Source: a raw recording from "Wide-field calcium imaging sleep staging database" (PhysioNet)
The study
A collection of GCaMP recordings from 12 mice, taken at 16.81 Hz and scored by the authors in 10 s epochs as wake, NREM sleep, REM sleep or artefact. The record states no treatment or stimulus, and does not give the GCaMP variant or the mouse line.

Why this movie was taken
It is one recording of many in a sleep-staging collection. This minute was picked to hold a change of state if there was one, not for what it shows, so it may be uneventful. The authors scored 0-30 s as NREM and 30-60 s as REM; a 10 s score cannot time a transition exactly. The single panel shows live widefield calcium signal over the whole dorsal cortex, front apparently up; single cells are not resolved. Mid-grey is baseline, white +1.5% and black -1.5%; outside the brain is black. The whole-brain mean appears to have been removed, so shared slow waves are hidden and regions can look opposed. There are 504 frames over 60 s (about 0.12 s each), each the mean of 2, enlarged 4-fold; the file check counts only about 252 as distinct. Contrast is fixed within this movie but differs between movies. Spatial scale is not recorded. No regions are labelled.

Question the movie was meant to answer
How is relative calcium activity distributed across the dorsal cortex over this minute, and does its pattern or timing differ between the epochs scored NREM and REM?

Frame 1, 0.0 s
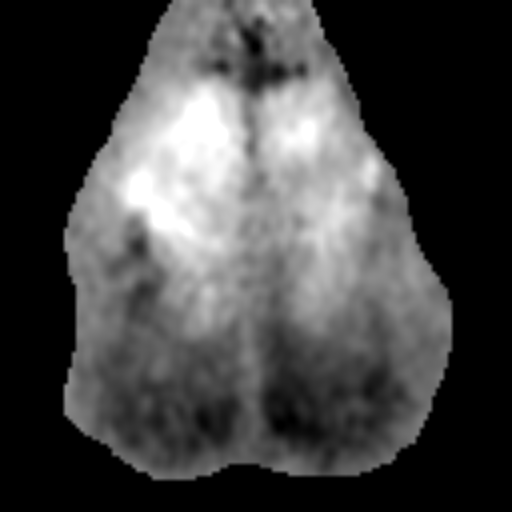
The dorsal cortex of a mouse is a sheet of interconnected areas: motor areas toward the front, somatosensory areas behind and to the side, retrosplenial cortex along the posterior midline and visual areas at the back. GCaMP brightens when calcium enters active cells, so each point reports pooled activity from many cell bodies and processes, smoothed by the sensor's slow kinetics. In NREM sleep, cortical and thalamic circuits normally alternate between firing and silence, producing slow waves; in REM, cholinergic drive rises, monoamine release falls and cortex usually becomes more desynchronised. The recording asks whether the regional balance changes between these states. With the whole-brain mean apparently removed, it can show only which areas lead or lag the rest.

In this epoch scored NREM, anterior cortex is relatively active while posterior cortex sits below the mean. Probable motor and somatosensory territories are bright in both hemispheres, more strongly and widely on one side, while probable visual and retrosplenial areas are dark on both. This could be a frontal up-state of a slow wave, caught while posterior areas are quieter, but one frame cannot show whether it travels or persists. The dark branching patch at the frontal midline probably reflects large veins rather than silenced neurons.

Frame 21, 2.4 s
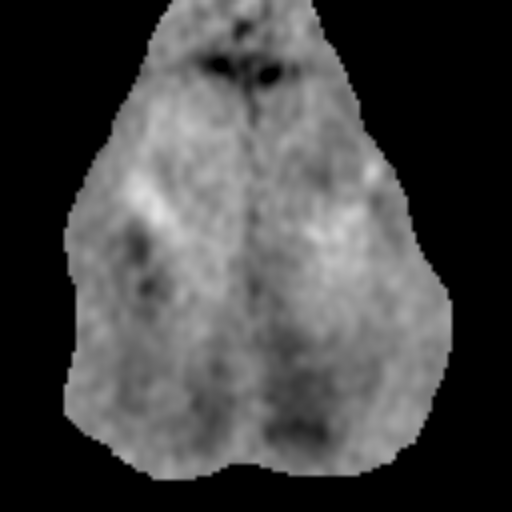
Frontal cortex produces a second, more symmetrical burst of relative activity and then falls back toward the brain average, so the opening pattern was transient. The first burst, stronger in one hemisphere, weakens by 0.4 s. By 0.8 s, activity is concentrated beside the midline in both hemispheres, probably in medial motor cortex. It stays high at 1.2 s, then fades over about a second. Posterior medial cortex, probably retrosplenial and medial visual, darkens and recovers alongside it.

Rise and decay on this timescale fit NREM slow waves, in which recurrent excitation sustains firing before adaptation and inhibition help end it. Callosal connections or shared thalamic input could align the hemispheres. No clear front-to-back wave appears; mean removal means the posterior darkening may be weaker or delayed participation rather than silence. The narrow lateral bright band and adjacent dark spots outlast both bursts, so part of that contrast probably comes from vessels rather than neuronal firing.

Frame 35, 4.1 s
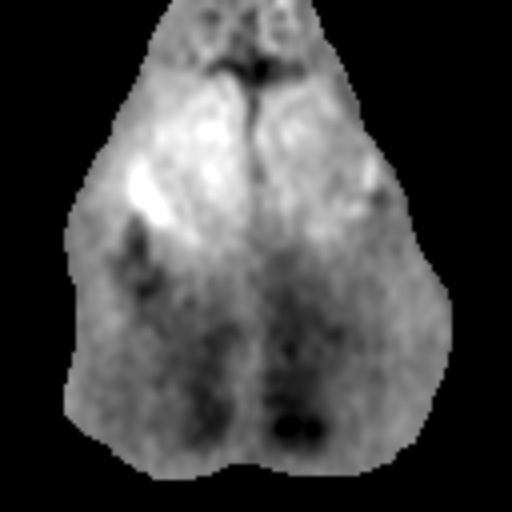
Frontal cortex enters a third burst, comparable to the earlier two but more one-sided, after posterior areas briefly take the lead. By 3.8 s, lateral posterior cortex, probably visual, rises above the brain average in both hemispheres, more strongly in one, while the probable parietal or posterior somatosensory areas in front of it dip. Within the next 0.3 s the balance flips: frontal motor territories brighten on both sides, more in the opposite hemisphere, and medial posterior cortex falls well below the mean.

So abrupt a bilateral rise fits recruitment into a NREM up-state through recurrent, callosal and thalamic excitation. No front sweeps forward between the two, so visual cortex probably did not trigger the frontal burst. A focal spot in one parietal area, seen only at 3.0 s, may be a local up-state.

The lateral band stays raised throughout, dipping at 3.7 s and strengthening with the frontal burst. It therefore probably carries considerable neuronal signal, perhaps from lateral sensorimotor cortex, on top of whatever slower component keeps it visible between bursts.

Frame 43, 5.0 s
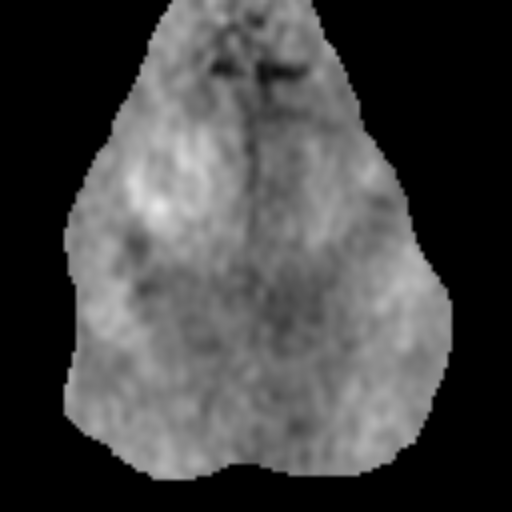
Frontal cortex ends its third burst in two pulses rather than one smooth decay. The first peaks near 4.2 s, and by 4.4 s both the frontal excess and the posterior medial deficit have largely collapsed. A second pulse builds to 4.7 s, then subsides by 5.0 s, leaving modest activity mainly in one hemisphere's probable lateral motor and sensorimotor cortex.

The second pulse recruits a different set of areas. Anterior and lateral territories revive strongly, while the medial cortex toward the rear of the motor region stays weaker on both sides. Those circuits may still be held back by adaptation or inhibition, or may have received less thalamic drive. A half-second repeat fits delta-range NREM activity, though one pair does not establish a rhythm.

The first collapse is fast for calcium sensors, which often decay more slowly. Posterior cortex catching up, with the shared rise then subtracted, probably contributes, so frontal neurons need not have fallen silent at 4.4 s.

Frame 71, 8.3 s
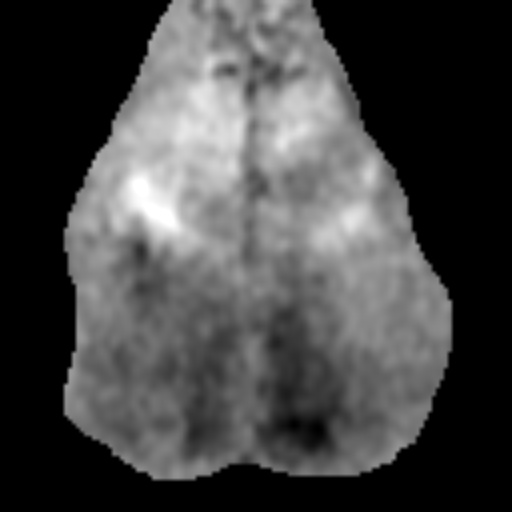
Frontal cortex launches another bilateral burst, then its activity separates into smaller territories. After a quiet spell at 5.6-6.1 s, motor areas brighten on both sides at 6.6-6.7 s. By 7.3 s the rear medial motor region, perhaps including limb sensorimotor cortex, drops back, and at 7.8 s it dips below the brain average in one hemisphere. Anterior motor cortex recovers and stays active through 8.3 s, as does the lateral band.

That band strengthens through 7.8 s, and a weaker mirror-image band appears opposite it from 7.3 s. Matched positions favour paired sensorimotor areas sharing callosal or thalamic drive, supporting a neuronal source, though uncorrected blood-volume changes could add to it.

Probable retrosplenial and medial visual cortex forms paired low strips beside the midline from 5.6 s, weakening at 7.3 s and deepening again by 7.7-8.3 s. Low retrosplenial rank is typical of mouse NREM sleep (PMC9653484). The darkest focus, in one hemisphere, has been low since the opening and only waxes and wanes here. It is therefore a standing low, either in relatively inactive neurons or in a slow vascular component, rather than a new dip.

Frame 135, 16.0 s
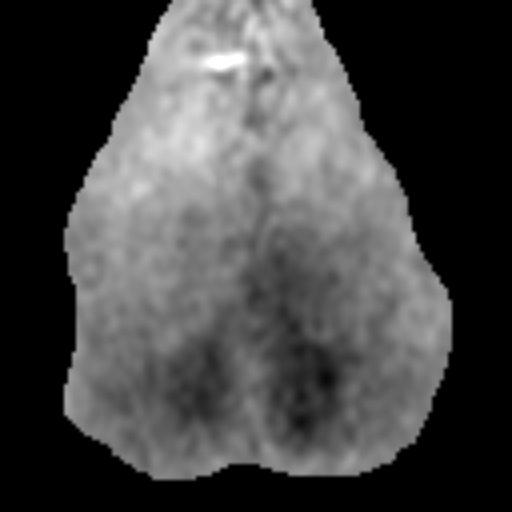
Frontal cortex fires a run of strong bilateral bursts, about as large as the opening ones, near 8.6-9.7, 10.5 and 12.3 s. Motor areas are active in both hemispheres, more so in the one with the strong lateral band, while probable retrosplenial and medial visual cortex lies far below the mean. About 0.4 s after the 10.5 s peak, frontal activity has dropped and paired parietal patches are raised, most clearly in the opposite hemisphere, where limb sensorimotor cortex had joined the burst. An up-state may have spread backward, but a fainter patch in that hemisphere was already present near 9.5-9.7 s, so parietal circuits may equally have fired on their own.

Regional differences nearly vanish at 13.5 s, which could mean shared quiet or shared activity. Weaker frontal bursts follow at 13.8-14.7 s. By 16.0 s the lateral band has faded, and the posterior deficit reaches forward into medial parietal cortex on one side. This irregular waxing still fits NREM, with the bursts getting smaller from 12.3 s on.

The bright streak at the frontal midline, where dark veins lay, is probably vascular or movement-related.

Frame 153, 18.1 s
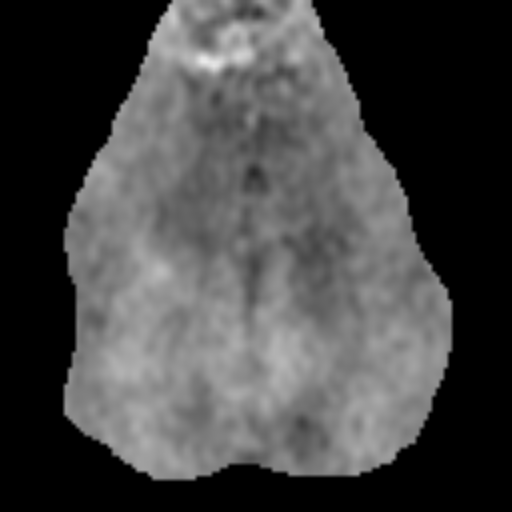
Frontal and posterior cortex swap relative rank as the weak frontal burst runs out. Motor areas fade by 16.3 s, revive slightly at 16.7 s, then lose most of their lead by 17.4 s, while lateral posterior cortex, probably sensory, rises in one hemisphere. Beside the frontal midline, a small medial motor patch in that hemisphere stays active to 17.8 s.

Within the next 0.3 s, motor and adjoining sensorimotor territories drop below the brain average on both sides, and probable retrosplenial and medial visual cortex recovers to or slightly above it, except for a small posterior focus. Frontal circuits may be entering a down-state as adaptation and inhibition follow firing, or posterior circuits may be entering an up-state; mean removal leaves both open. The modest reversal resembles the one at 3.8 s, so it does not by itself mark REM.

The streak at the frontal midline flips to dark and back within about a second, independently of neighbouring cortex, strengthening the vascular or movement reading.

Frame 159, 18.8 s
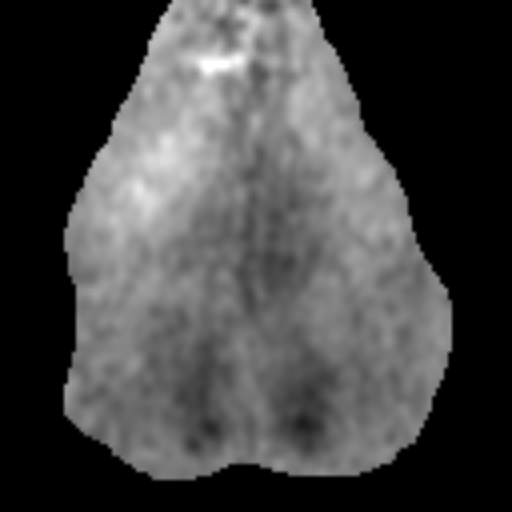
Frontal cortex ends its spell of low rank and regains the lead within about half a second, but the recovery favours lateral territories. Motor areas remain below the brain average at 18.3 s, return close to it by 18.4 s and are modestly raised on both sides at 18.5 s. By 18.8 s the excess is concentrated in one hemisphere's probable lateral motor and sensorimotor cortex, while the medial cortex at the rear of the motor region is low. As in the second pulse at 4.7 s, those medial circuits may be recruited less or later.

Probable retrosplenial and medial visual cortex shifts the other way: paired foci emerge at 18.5 s and are darkest at 18.7 s, then ease slightly while lateral frontal activity is still growing. The two regions are therefore not exact mirror images, so mean subtraction alone probably does not explain the dip. A low phase this brief fits a NREM down-state, with adaptation wearing off before firing resumes, though posterior activation could also have produced the earlier reversal.

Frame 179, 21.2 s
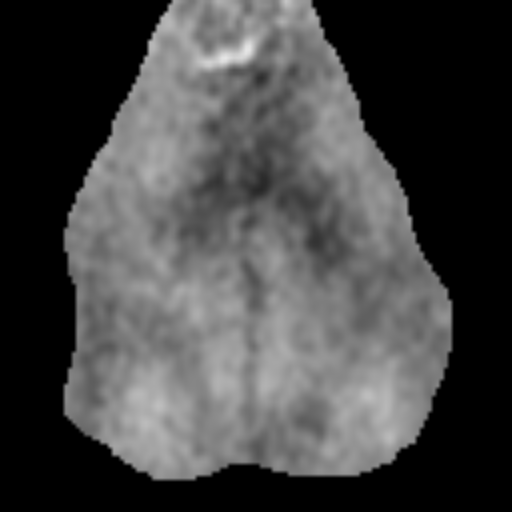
Frontal cortex fires two bilateral bursts about a second apart, then its medial part drops to low rank. The one-sided lateral activity fades by 19.2 s and revives briefly on both sides at 19.3-19.4 s. Motor areas then build to a burst at 20.0 s, while cortex behind them stays low. After partial decay, with paired limb territories low by 20.5 s, the 20.8-20.9 s burst reaches further back and lifts the rear motor and limb sensorimotor territories that the first had left out. They may have recovered from adaptation or received broader thalamic drive.

By 21.2 s those territories and medial motor cortex are the lowest, while probable visual cortex rises above average on both sides. Lateral frontal cortex only returns near the mean, so the reversal is regional. A medial down-state following intense firing is plausible, but a posterior up-state with mean removal could produce much of so rapid a swing.

The paired posterior deficits at 20.9 s flank a thin midline strip that changes little. That strip lies where the sagittal sinus would damp the signal, so the deficits beside it may include retrosplenial as well as medial visual cortex.

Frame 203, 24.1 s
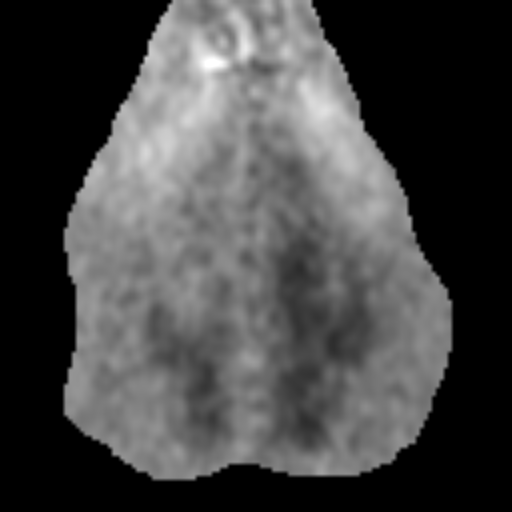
Frontal and visual cortex now trade the lead repeatedly, at intervals of about half a second to a second. Motor areas recover modestly by 21.7 s as paired strips of probable medial visual cortex drop. From 21.9 to 22.5 s both probable visual areas form compact, matched foci of high activity, their clearest so far, perhaps through callosal or thalamic input. Anterior frontal cortex stays near the mean, but rear motor and limb territories dip as the foci appear, so the visual lead combines recruitment at the back with loss of rank in sensorimotor cortex. The narrow dark midline line is probably the venous sinus.

Motor areas lead again at 22.7 s and lose it by 23.1 s. They then fire a brief bilateral burst at 23.3-23.5 s, while medial posterior and parietal cortex drops. Within one frame, at 23.6 s, rear motor and limb sensorimotor territories form a low arc and visual cortex leads once more; by 24.1 s lateral frontal cortex is high on both sides. Changes this quick cannot all be the decay of a calcium sensor, so activity rising elsewhere, seen through mean removal, probably contributes. Mouse NREM sleep is known to alternate between occipital-led and sensorimotor-led patterns (PMC9653484), which this resembles.

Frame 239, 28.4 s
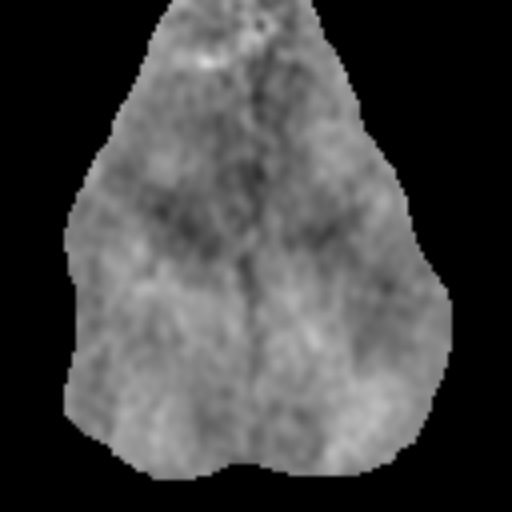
Frontal cortex produces three more bilateral bursts, then posterior cortex takes the lead. At 24.8 s paired foci in probable limb sensorimotor cortex drop low while one hemisphere's lateral visual area is raised; at 25.0 s frontal cortex fires, and by 25.5 s activity lingers in that hemisphere's lateral band. At 26.3 s rear medial motor cortex falls low on both sides. Lateral motor areas then fire at 26.9 s, lose most of their lead by 27.3 s and fire again at 27.5-27.7 s, so this was two bursts about 0.7 s apart. Medial visual cortex is low during both. At 28.4 s frontal medial and paired sensorimotor territories are low, while parietal and lateral visual cortex are modestly raised. Repeated pairing suggests shared callosal or thalamic drive.

The bursts now leave out rear medial motor and limb cortex, which stay below the mean even at the peaks, unlike the early bursts that filled the motor region. Frontal recruitment is therefore narrowing while the epoch is still scored NREM. That could be an early sign of the coming state change, though a slow vascular shift would look similar. The thin posterior midline strip contrasts with its flanks in both phases, as expected of an overlying sinus.

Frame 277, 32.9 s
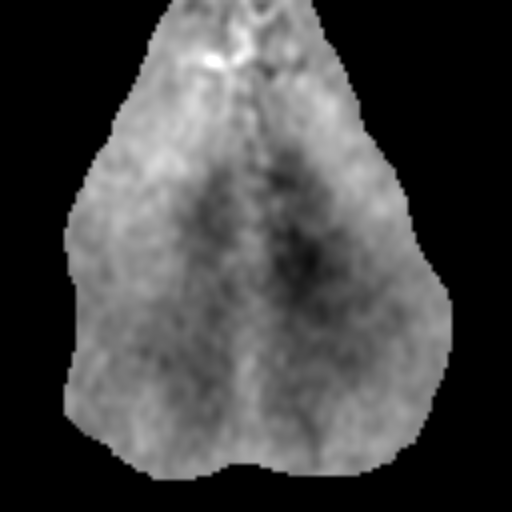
Cortex drifts toward a parietal low around the scored change from NREM to REM, with frontal bursts becoming weak. Frontal and posterior areas still trade rank quickly at 28.5-29.9 s, including a paired medial posterior dip at 28.7 s. One hemisphere's parietal cortex is mostly low from 29.6 s, but it returns to about the mean for a moment at 31.5-31.7 s, where a compact patch brightens. From 32.0 s it is persistently low and deep, and by 32.9 s the low zone reaches rear medial motor cortex in both hemispheres as lateral motor areas rise. In the opposite hemisphere, a probable somatosensory patch is active by 30.7 s, clearest near 31.4 s, then fades, suggesting local recruitment.

Smaller frontal-posterior swings could mean that rising cholinergic tone is replacing slow waves with REM-like activity. Other mouse imaging finds retrosplenial and visual activity dominant in REM (PMC9653484), which is not evident here. In mice blood volume rises further from NREM into REM over tens of seconds (PMC7758068) and, if uncorrected, could deepen a lasting deficit. The frontal midline streak, mostly bright since about 18 s, may be vascular too, but it does not date this boundary.

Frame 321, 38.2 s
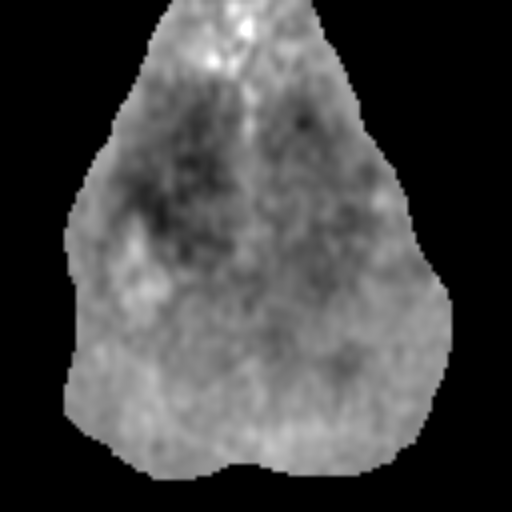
Cortex keeps a parietal and limb deficit for about four more seconds, with short breaks, then swaps ranks. The low is deepest near 34.1 s and involves both hemispheres, one more than the other. In the less affected hemisphere, the low zone separates into a posterior part and a compact patch in probable limb sensorimotor cortex, while frontal cortex is only mildly raised. Parietal cortex briefly returns toward the mean at 36.5 s and again at 37.5 s, while the back edge of visual cortex stays near or above it. Each time, motor cortex in the less affected hemisphere dips. By 38.2 s, motor and limb sensorimotor areas have fallen below the brain average on both sides, most deeply in that same hemisphere, and posterior cortex has returned to or slightly above it. A lateral somatosensory patch there stays active, so the frontal drop spares its neighbour.

The frontal drop was thus built up in steps rather than in one jump. Local slow waves persist in the input layers of mouse primary sensory cortex during REM (reviewed in PMC6560081), so a regional down-state is possible; posterior activation with mean removal is the alternative. Parietal lifts lasting a few tenths of a second are too quick for blood volume, which could still contribute to the underlying low.

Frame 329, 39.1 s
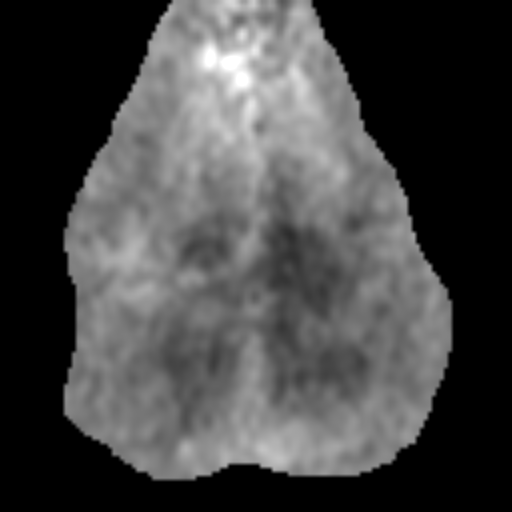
Frontal cortex ends its low-rank spell within about 0.3 s, and the deficit returns to parietal and medial posterior cortex, so the swap at 38.2 s was a brief interruption of the longer imbalance. Motor areas recover first in the less depressed hemisphere. By 38.5 s paired foci in probable parietal or trunk and hindlimb sensorimotor cortex have dropped; they deepen by 38.6 s, ease, then deepen again at 39.0 s in one hemisphere. By 39.1 s the low zone extends into probable medial visual cortex, while medial frontal cortex is modestly raised and the back edge of visual cortex stays near or above the mean.

A down-state spreading backward is possible, but the deepest parietal loss lies opposite the deepest frontal one, so simple travel is unlikely. Changes this fast probably include other areas' firing, seen through mean removal. The lateral somatosensory patch persists, weaker. In this epoch scored REM, regional switching therefore continues, without clear retrosplenial activation.

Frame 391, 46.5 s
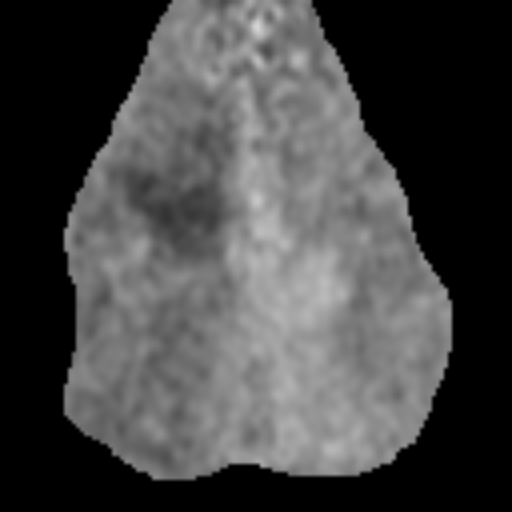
Cortex moves its low zone out of medial posterior areas, and frontal cortex still produces a few bursts before the deficit becomes a difference between hemispheres. Medial frontal cortex peaks at 39.2 s, then fades. By 40.3 s probable retrosplenial and medial visual cortex is back near or above the mean, while rear motor and limb sensorimotor territories are low on both sides. At 41-42.4 s the deficit is deepest in limb and parietal cortex, especially in one hemisphere; it then weakens, but a broad parietal low remains there at 44.0 s.

Anterior motor areas lead on both sides at 43.2 s, and at 44.8 s medial motor cortex fires mainly in the hemisphere with the deeper parietal low. Activity then lingers along the medial frontal strip until about 46 s. By 46.5 s that has faded, the parietal area is modestly raised, and the opposite hemisphere's motor and sensorimotor cortex is low.

So REM scoring has not abolished frontal bursts; these are smaller and further apart than before. Paired lows suggest shared thalamic or callosal withdrawal of drive; the later split suggests local down-states, though activity elsewhere or blood volume could contribute. Cortex along the midline at 45.3 s is raised mainly at the front, so it is weak evidence for retrosplenial activation.

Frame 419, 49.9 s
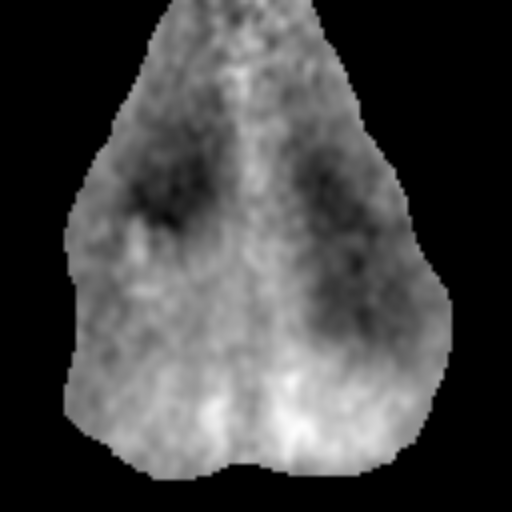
Cortex now holds the reverse of its usual NREM layout: sensorimotor areas are low and posterior cortex leads. The hemispheric split at 46.5 s was brief, because by 47.1 s the opposite motor and limb sensorimotor territories have dropped too. Limb territories then stay low on both sides to 49.9 s except for a partial lift near 48.7 s, while anterior motor cortex returns to or slightly above the mean between 47.7 and 48.7 s. In that second hemisphere the deficit reaches back into probable posterior somatosensory cortex. Its motor part recovers by 49.3 s and drops again by 49.9 s, so neighbouring circuits keep partly separate timing.

Probable medial visual and adjoining retrosplenial cortex is raised on both sides from about 46.8 s, eases at 48.7 s and is strongest at 49.9 s. This is the clearest match so far to the occipital and retrosplenial activation, with suppressed motor cortex, reported in mouse REM (PMC9653484), perhaps supported by cholinergic drive. The sensorimotor low may combine local withdrawal of drive with mean removal. Because limb cortex drops abruptly at 47.0 s, when posterior cortex has risen only part of the way, subtraction of posterior activity alone explains it poorly; slow blood-volume changes could still contribute.

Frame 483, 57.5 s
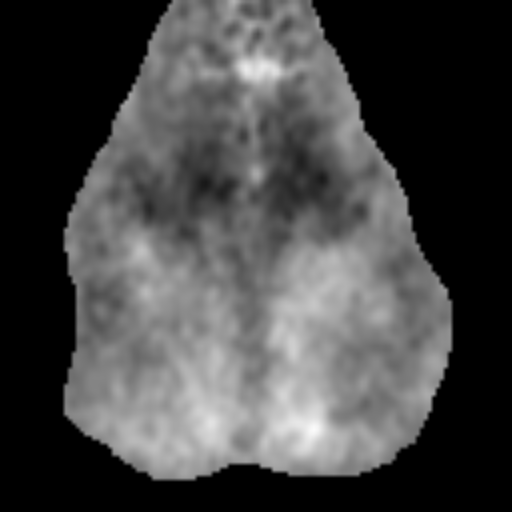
Medial posterior cortex sends its activity up to the strongest level of this minute, then lets it fade while motor and limb cortex stays low. Probable medial visual cortex climbs first, half-way up by 49.9 s and peaking near 52 s almost equally in both hemispheres. Activity extends forward beside the midline, probably through retrosplenial cortex, from about 51.3 s, and parietal cortex follows from about 51.2-51.8 s, peaking at 53-54 s. Parietal recruitment is far stronger in the hemisphere with the larger somatosensory deficit; that deficit shrinks sideways and has largely lifted by 55.0 s. The order fits forward spread through retrosplenial, visual and parietal connections, or staggered local recruitment.

The surge resembles the retrosplenial and visual activation reported in mouse REM (PMC9653484), where pontine, cholinergic and hippocampal input may contribute. By 55.0 s it has weakened, yet one motor area sinks further until about 56.4 s, so subtraction of posterior activity alone does not explain the frontal deficit. Frontal cortex as a whole stays below the mean in every frame from 50 s on, so the NREM-like frontal bursts have truly stopped here; slow blood-volume changes could still contribute to the depth of the low.

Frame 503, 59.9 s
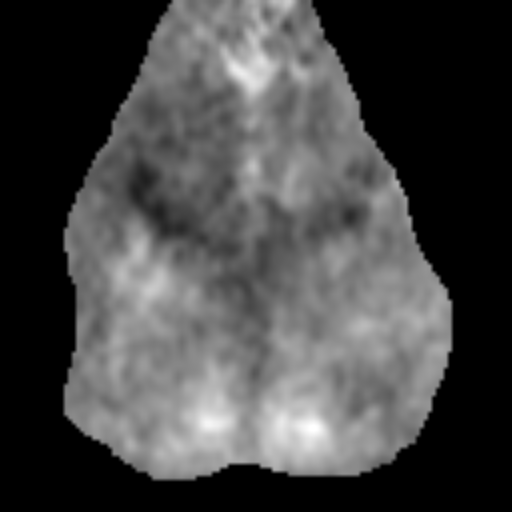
Visual cortex keeps its lead to the end of the minute, while the sensorimotor deficit is reshaped rather than reversed. Paired foci in probable medial visual cortex stay active throughout, but parietal activity in one hemisphere, still visible at 57.9 s, fades to the mean by 58.8 s. Anterior motor cortex rises briefly at 58.3-58.7 s, ahead of the still-low limb sensorimotor band. By 59.5 s that band's medial core has largely recovered, and by 59.9 s an arc at its lateral and rear margins is low, especially in one hemisphere, beside an active somatosensory patch. Because the visual foci change little meanwhile, mean removal from them alone cannot explain this shift; local inhibition or changing thalamic drive could.

Probable retrosplenial cortex near the midline falls slightly below the mean here, so the REM match now rests more on visual cortex, though the sinus obscures this strip. Overall, frequent frontal bursts in NREM gave way by degrees to smaller swings and a posterior-led pattern in REM, with no sharp switch resolved.

